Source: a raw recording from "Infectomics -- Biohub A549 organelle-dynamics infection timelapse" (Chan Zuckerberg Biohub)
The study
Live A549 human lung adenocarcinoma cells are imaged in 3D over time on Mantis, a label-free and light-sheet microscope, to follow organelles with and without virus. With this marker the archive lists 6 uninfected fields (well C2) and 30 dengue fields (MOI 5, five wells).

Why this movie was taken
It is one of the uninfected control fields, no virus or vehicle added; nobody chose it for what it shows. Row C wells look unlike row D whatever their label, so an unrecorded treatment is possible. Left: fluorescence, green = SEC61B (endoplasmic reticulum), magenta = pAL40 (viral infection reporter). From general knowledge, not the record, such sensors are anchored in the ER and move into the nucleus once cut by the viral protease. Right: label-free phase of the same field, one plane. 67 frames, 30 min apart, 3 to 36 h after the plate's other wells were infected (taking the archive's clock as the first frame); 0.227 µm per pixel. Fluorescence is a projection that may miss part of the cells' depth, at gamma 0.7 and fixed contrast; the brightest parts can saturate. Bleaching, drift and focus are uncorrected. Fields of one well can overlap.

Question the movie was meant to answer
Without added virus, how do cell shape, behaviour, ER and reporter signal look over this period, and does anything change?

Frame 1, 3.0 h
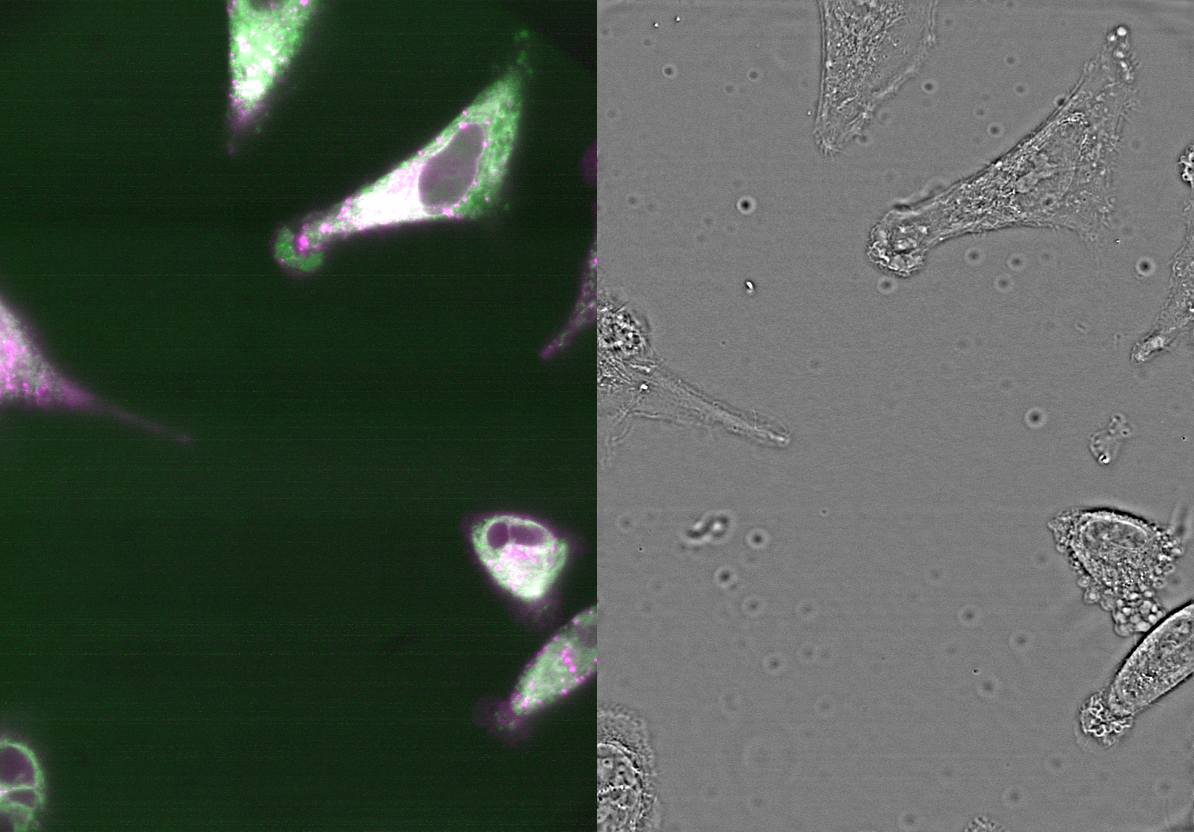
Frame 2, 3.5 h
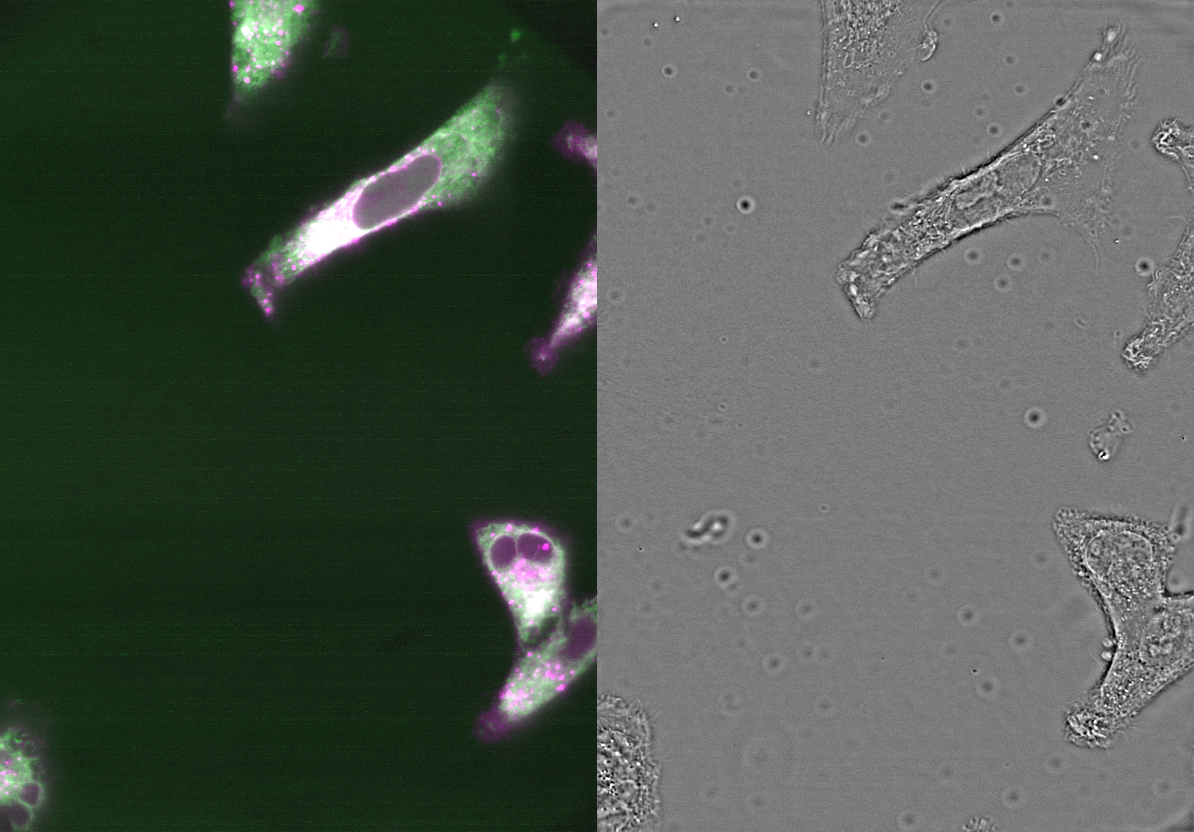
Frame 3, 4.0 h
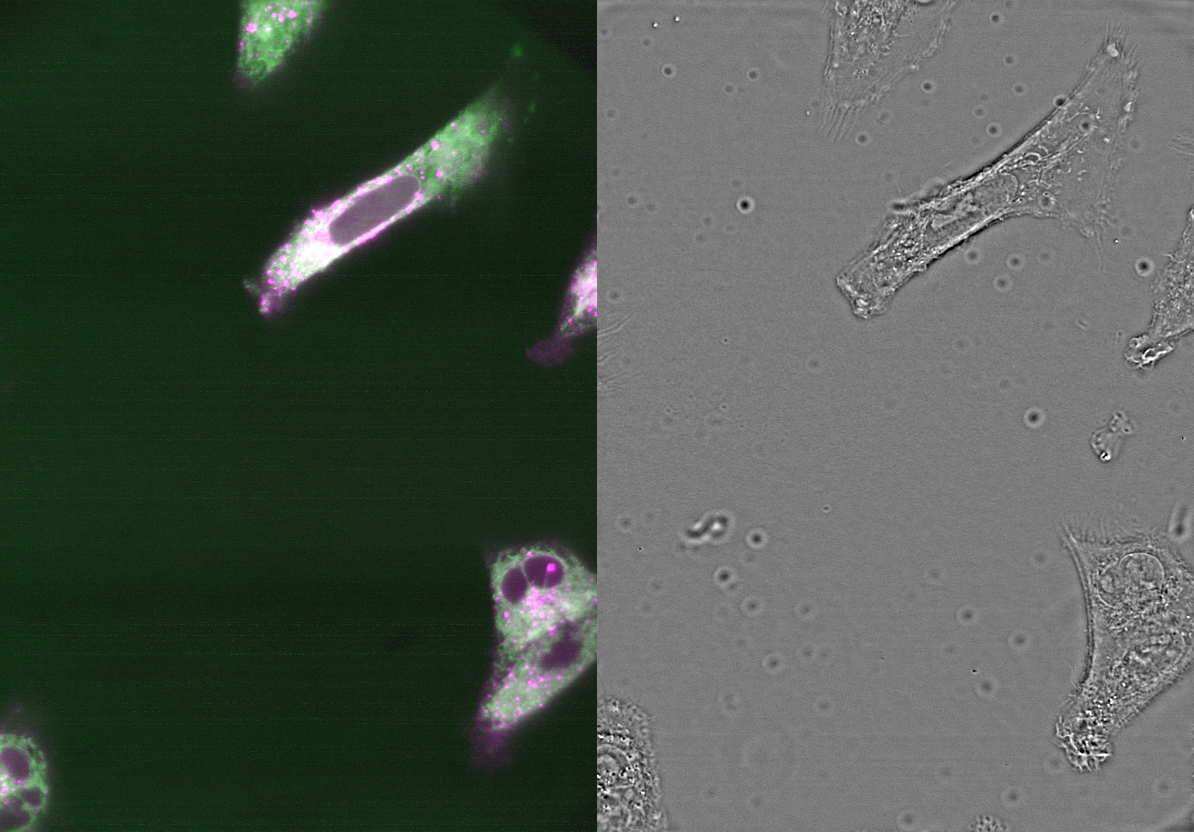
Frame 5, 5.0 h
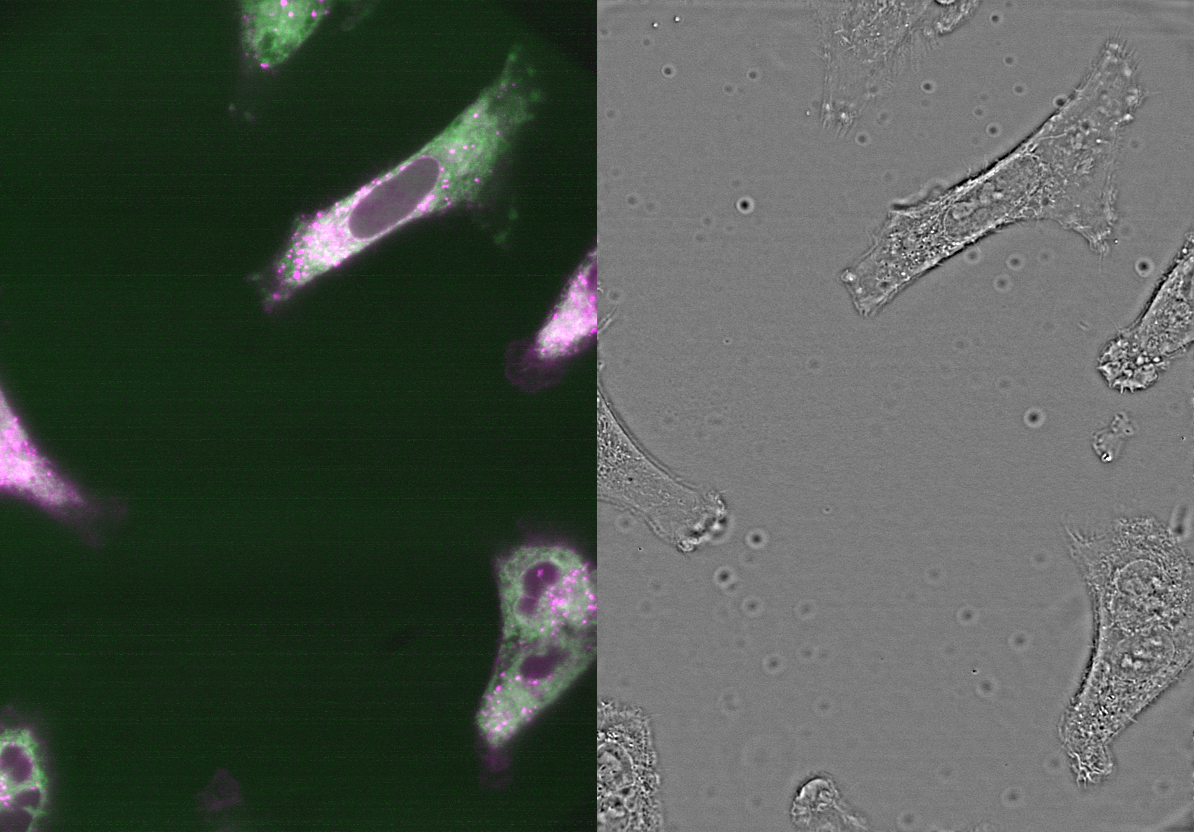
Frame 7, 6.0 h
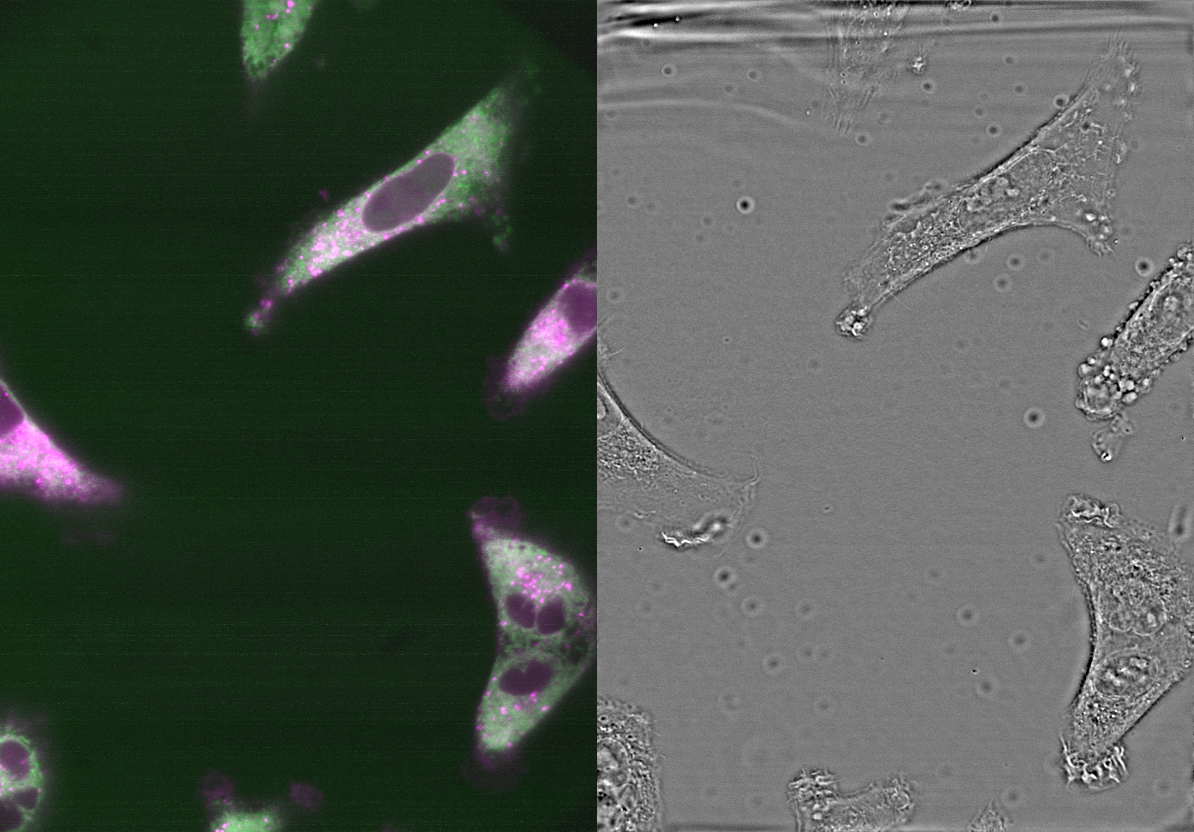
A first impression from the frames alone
Signal loss depends on residence in the field: late arrivals are bright and punctate, long-term residents dim. Seen: the spindle cell lost about three quarters of its reporter and nearly two thirds of its SEC61B by 28 h (earlier measurement). Cells crawling in at 27-36 h have bright reticular SEC61B and reporter puncta at the same contrast. A change in laser, focus or medium affecting the whole well should dim newcomers too. Inference: cumulative light dose, by bleaching and possibly phototoxicity, is the simplest cause. This control would then be partly an illumination experiment, and infected fields could carry the same bias. Clonal differences in expression remain possible.

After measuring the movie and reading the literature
Imaged cells fade; some newcomers arrive brighter
In uninfected human lung cells filmed for 33 hours, both fluorescent labels faded in nearly all cells followed from the start while many, but not all, later arrivals were brighter, which fits fading by imaging light but does not prove it.

In this uninfected control both labels fade. About 10 of 11 distinct cells followed from the start lost 16-60% of their SEC61B within roughly ten frames; the eleventh, cut by the field edge, gave conflicting values. The spindle cell lost 64% of SEC61B and 81% of reporter by frame 55, and its integrated signal fell too at nearly constant area.

The newcomer half of the observation is a tendency. In the main movie two arriving cells were brighter than the spindle in the same frames; one entered from the left edge, the other from below and then divided. Across five fields of the well, 19 of 27 late edge-touching tracks peaked above the median of other objects and 8 did not, and that list includes re-linked residents and cut cells. Their punctate look is partly brightness.

The deciding test, imaging unexposed cells of the same well, cannot be run here. The best substitute came out inconclusive. Two pairs of fields overlap by half, so cells in the strips should receive more light. Counting all objects, strip cells were dimmer at frame 66 (12 v 25, p=0.011), but without edge-touching objects the difference vanished (8 v 10, p=0.39), and early fading per cell was similar inside and outside. I therefore do not use the strips as proof.

The support that remains is timing. In field 0002 two newcomers dimmed over hours in which two tracked residents barely changed. One began as bright as residents at the start but spread as it entered; the other kept its area but was thin and came from the vignetted corner, where projection depth could matter. Against this, a bright patch in well D2 kept its SEC61B for 45 frames, so expression differs between cells, and one reporter-rich resident later brightened in SEC61B.

Seen: fading of most residents, and brighter arrival of many newcomers. Inferred: cumulative imaging light, chiefly bleaching against synthesis, as the main cause (about 70%). Untested: bleaching versus reduced expression, phototoxicity, and any bias in infected fields. An early whole-well change is the strongest rival.

No paper accompanies the record, which says bleaching is uncorrected and fields may overlap. Fading with dose is textbook; the nearest paper opened measures cumulative-dose harm in yeast (PMC7718758). Nothing is new in principle; the use is a caution about comparing absolute intensities in this dataset.

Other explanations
1. Whole-well decline early on (laser, medium, settling or thinning of cells, silencing). For: 10 of 11 early cells fall together in the first hours, the strips do not fall clearly faster, and 8 of 27 late edge tracks are not bright. Against: 0002 newcomers start as bright as frame-2 residents and then fall while neighbours are flat. About 12% as main cause.

2. Clonal expression differences. For: D2's bright patch stays at SEC61B 0.48-0.49 while residents fall 0.205 to 0.144, though its reporter falls 0.18 to 0.13 and new cells join; a bright green lineage in 0001 stays brightest. Against: it cannot explain within-cell decay. Very likely a contributor to newcomer brightness; about 10% as the main cause of the newcomer/resident contrast.

3. Spreading, division, edge cutting and projection depth. For: the first 0002 newcomer spreads, B divides, and the second 0002 newcomer is thin and moved in from the vignetted corner, so it may be partly outside the projected depth. Against: the spindle's integrated signal fell 69% (SEC61B) and 84% (reporter) at near-constant area. About 8% as main cause.

4. Optical shading. Against: 44 same-cell pairs in two fields gave median ratios 1.04 (green) and 0.91 (reporter). Under 3%.

5. Light-reduced expression or health instead of bleaching: follows dose equally and cannot be separated; it sits inside the 70%.

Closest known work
Nearest opened: PMC7718758 (passages), yeast time-lapse in which growth harm depends on cumulative light dose, bleaching was measured, and positions were imaged once to exclude bleaching. Same: dose accounting and the bleaching confound. Different: yeast, deliberate doses, growth read-out.
PMC9640912 (opened, passages): dual ER/protease reporter in U2OS cells, mock and dengue, imaged every 20 min for 20 h, read out as a nuclear reporter/ER ratio. Same: assay type and mock control. Different: the passages read do not treat residence in view.
PMC7871415 (abstract only): bleaching decay in time-lapse and its correction.
PMC3415426 (abstract only): bleaching by image capture in FRAP.
PMC11180605 (abstract only): fluorescent-protein bleaching and phototoxicity.
Left as new: nothing in principle; only the warning that this dataset's absolute intensities may depend on residence.

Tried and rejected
- Overlap strips as a dose experiment: positive on all objects, lost when edge-touching objects were removed, and not seen in early per-cell loss. Withdrawn as independent proof. The zone fractions in a check (SEC61B kept 0.40-0.42 in strips, 0.47-0.73 outside; reporter 0.23-0.30 v 0.34-0.56) include newcomers, have the same weakness, and count pixels rather than cells.
- Shading rejected by same-cell pairs.
- A single step in laser or focus rejected: no spindle step at background steps f13 or f31.
- Spreading rejected for the spindle only.
- Fluorescence area not used for growth, because faded cells shrink under a fixed threshold.
- Projection: it may not span the cell depth, so thickness or height changes can alter a mean. This could contribute to single cells that round, spread or enter from the vignetted corner; it does not readily explain most early cells falling. Mean values hide puncta; gamma and saturation compress early brightness.

